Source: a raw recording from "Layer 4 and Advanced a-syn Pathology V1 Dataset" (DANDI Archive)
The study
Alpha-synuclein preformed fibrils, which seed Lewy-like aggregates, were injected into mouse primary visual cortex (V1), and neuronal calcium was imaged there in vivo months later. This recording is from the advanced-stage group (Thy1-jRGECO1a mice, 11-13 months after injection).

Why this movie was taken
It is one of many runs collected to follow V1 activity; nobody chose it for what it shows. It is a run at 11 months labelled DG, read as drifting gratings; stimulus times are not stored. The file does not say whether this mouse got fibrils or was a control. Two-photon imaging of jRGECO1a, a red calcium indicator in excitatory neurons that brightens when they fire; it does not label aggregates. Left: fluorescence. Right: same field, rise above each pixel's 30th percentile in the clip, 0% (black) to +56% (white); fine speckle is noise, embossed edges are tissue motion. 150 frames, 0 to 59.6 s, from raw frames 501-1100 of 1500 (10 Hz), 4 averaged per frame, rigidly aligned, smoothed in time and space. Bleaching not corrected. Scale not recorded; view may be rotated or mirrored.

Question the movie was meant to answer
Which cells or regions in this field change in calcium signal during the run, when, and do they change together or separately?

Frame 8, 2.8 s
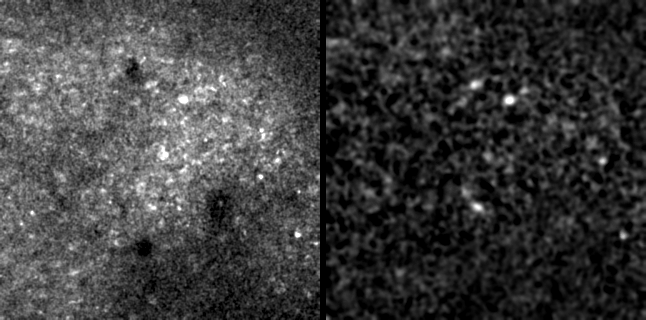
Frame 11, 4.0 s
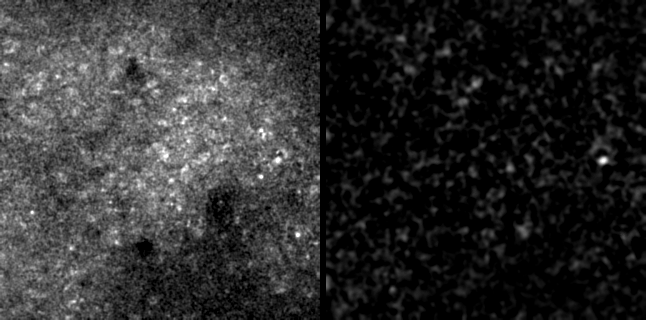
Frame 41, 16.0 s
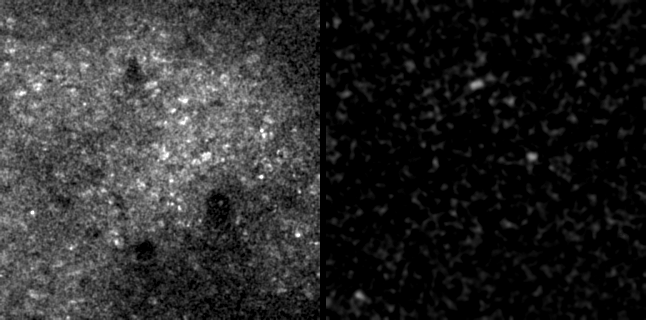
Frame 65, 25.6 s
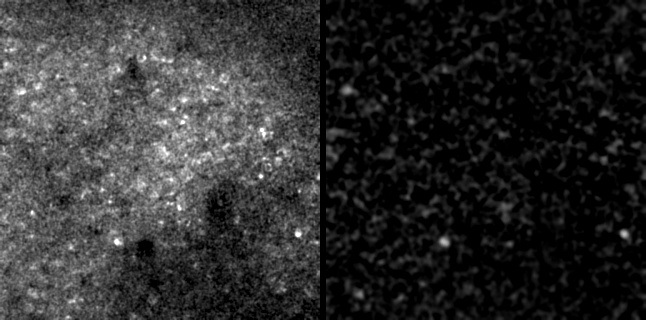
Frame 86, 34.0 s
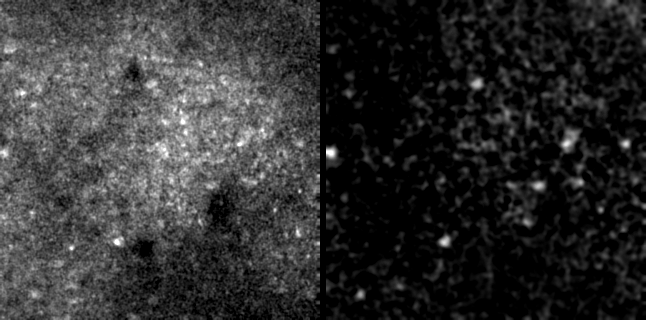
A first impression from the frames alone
V1 neuropil carries a steady 4 s calcium rhythm, probably evoked by repeated gratings. Seen: the mesh between sites rises across the field near 2.8, 6.8, 10.8, 15, 18.8, 22.8, 27.2, 30.8, 35.2, 38.8, 42.8, 47.2, 51.2, 55 and 58.8 s. The kymograph shows the same rises as repeated vertical bands. Size varies from about 6 to 13%, but spacing stays near 4 s. From my earlier notes: the rise scales with local fluorescence, another grating run from this mouse has a similar phase, and its spontaneous run has almost no rhythm. Established: neuropil pools many inputs and responds reliably to gratings. Inference: the run's missing trial schedule can be recovered from the neuropil, so stimulus-locked and unlocked firing could be separated without logs.

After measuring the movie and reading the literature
V1 background brightens every four seconds, like gratings
The fine mesh of nerve fibres across this patch of mouse visual cortex brightens about every 4 seconds, most likely because a grating was shown on that schedule, which would be an ordinary visual response and says nothing about disease.

The main limit comes first: no stimulus log, full raw run or blank area could be examined, so the cause is inferred. The observation itself is confirmed. The field brightens about every 4 s at the times listed, with a spectral peak at 0.248 Hz. All 14 complete cycles are positive, and it persists with bright cells masked and keeps its phase. It is not purely 4 s: the largest rise, at 32.8 s, is half a cycle off the beat. Surrogates reject chance at three of four autoregressive orders; the highest gives p=0.064.

The signal behaves mostly like indicator fluorescence. In blocks not cut off by the display floor, amplitude is proportional to brightness with zero intercept, and three shadows rise less than a uniform light leak would predict after the cut-off is simulated. I withdraw an earlier darkest-pixel test, because most of those values are clipped. Two results go the other way: the dim upper-right corner rises as much as a leak would, and three other grating runs have intercepts near 30% of their mean amplitude. Some leak or out-of-focus background there is possible. Motion and focus follow the rhythm weakly.

Two of four other grating runs show the rhythm at every surrogate order (1127 second run and 1166), and two depend on the order (1165, 1223). The one spontaneous run has 0.8% amplitude against 1.7-3.5% in the five grating runs and is not significant. However, its best fold is also 4.00 s, its 2 s component is significant, and it was taken a month later. I therefore put gratings on a 4 s cycle at about 85%. Alignment and smoothing cannot make such a cycle; aliasing by four-frame averaging is unlikely but untested.

The first reader's further claim, that the trial schedule can be recovered, is not shown. Period is readable in three of five grating runs. Alignment to file start is suggestive (p=0.055). Cell events were not clearly locked, and grating order was not recovered. Onset and offset are unidentified.

Biologically this is expected. Strong, reliable, shared neuropil responses to drifting gratings in mouse V1 are reported in PMC5519560, and V1 cells of Thy1-jRGECO1a mice respond to gratings in PMC6181368. What remains is a practical possibility, a trial clock for unlogged runs. Nothing here bears on fibrils, as injection status is unknown. Logs, or folding all raw frames of every run, would decide it.

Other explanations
1) Stimulus light leak (about 5% as main cause here). For: whole field, regular; the dim upper-right corner rises as a leak would; intercepts are 30%, 28% and 29% of the mean amplitude in 1127 second run, 1165 and 1166, so a partial leak or out-of-focus background there is not excluded. Against: zero intercept in this run, and all 3 shadows rise less than the clipping-corrected leak prediction. Leak would still mean a 4 s stimulus.
2) Intrinsic slow rhythm, breathing or vasomotion (about 7%). For: the 4.00 s best fold in the spontaneous run; high-order AR p=0.064. Against: 0.249 Hz in two mice, and small in the spontaneous run.
3) Motion, focus or laser cycling (about 3%). Against: weak correlations; laser cycling should scale every run alike, but the spontaneous run has 0.8%.
4) Processing: rigid alignment and 1-2-1 smoothing cannot create a 4 s cycle; the effect is in the left panel, not only dF/F. Four-frame averaging could alias a roughly 2.25 Hz rhythm to 0.25 Hz, but would cut it about ninefold (inference; not testable without raw frames). The clip is a 60 s excerpt, so stability outside it is untested.
5) Fibril effect: no evidence; injection status unknown.

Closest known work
Nearest: PMC5519560 (opened at passages): mouse V1 L2/3 neuropil responds strongly to drifting gratings, more reliably than neighbouring somata, coherent to at least 200 um. Same: grating-driven, spatially shared neuropil signal. Differs: OGB/GCaMP6s, known stimuli, no fibrils. Left as new: only reading a possible 4 s clock from unlogged archive runs.
PMC6181368 (opened at passages): Thy1-jRGECO1a V1 cells respond to gratings in 8 directions; same indicator line type, cells not neuropil.
PMC8643497 (opened at passages): fibril-seeded mice, S1, higher activity and synchrony; no gratings in the passages returned.
PMC5823956 (FISSA; not opened, abstract opening): neuropil contamination of cell traces. A search for inferring stimulus timing returned no match; weak evidence of absence.

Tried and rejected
Darkest-0.5%-of-pixels leak test: withdrawn, because 51-99% of those pixel values sit at the display floor, which suppresses any rise. Raw shadow comparison: kept only after the clipping correction. AR(2) p-values from a check were replaced by the order scan; its 0.5 Hz result is below 0.05 at every order in the spontaneous run too (p 0.0015-0.033), so the 2 s harmonic is not specific to gratings. Hann-windowed local-mean ratio: not useful, as neighbours include the main line. Cell-event locking: negative, though neuropil subtraction can bias it. Repeat-lag search for grating order: no consistent lag.

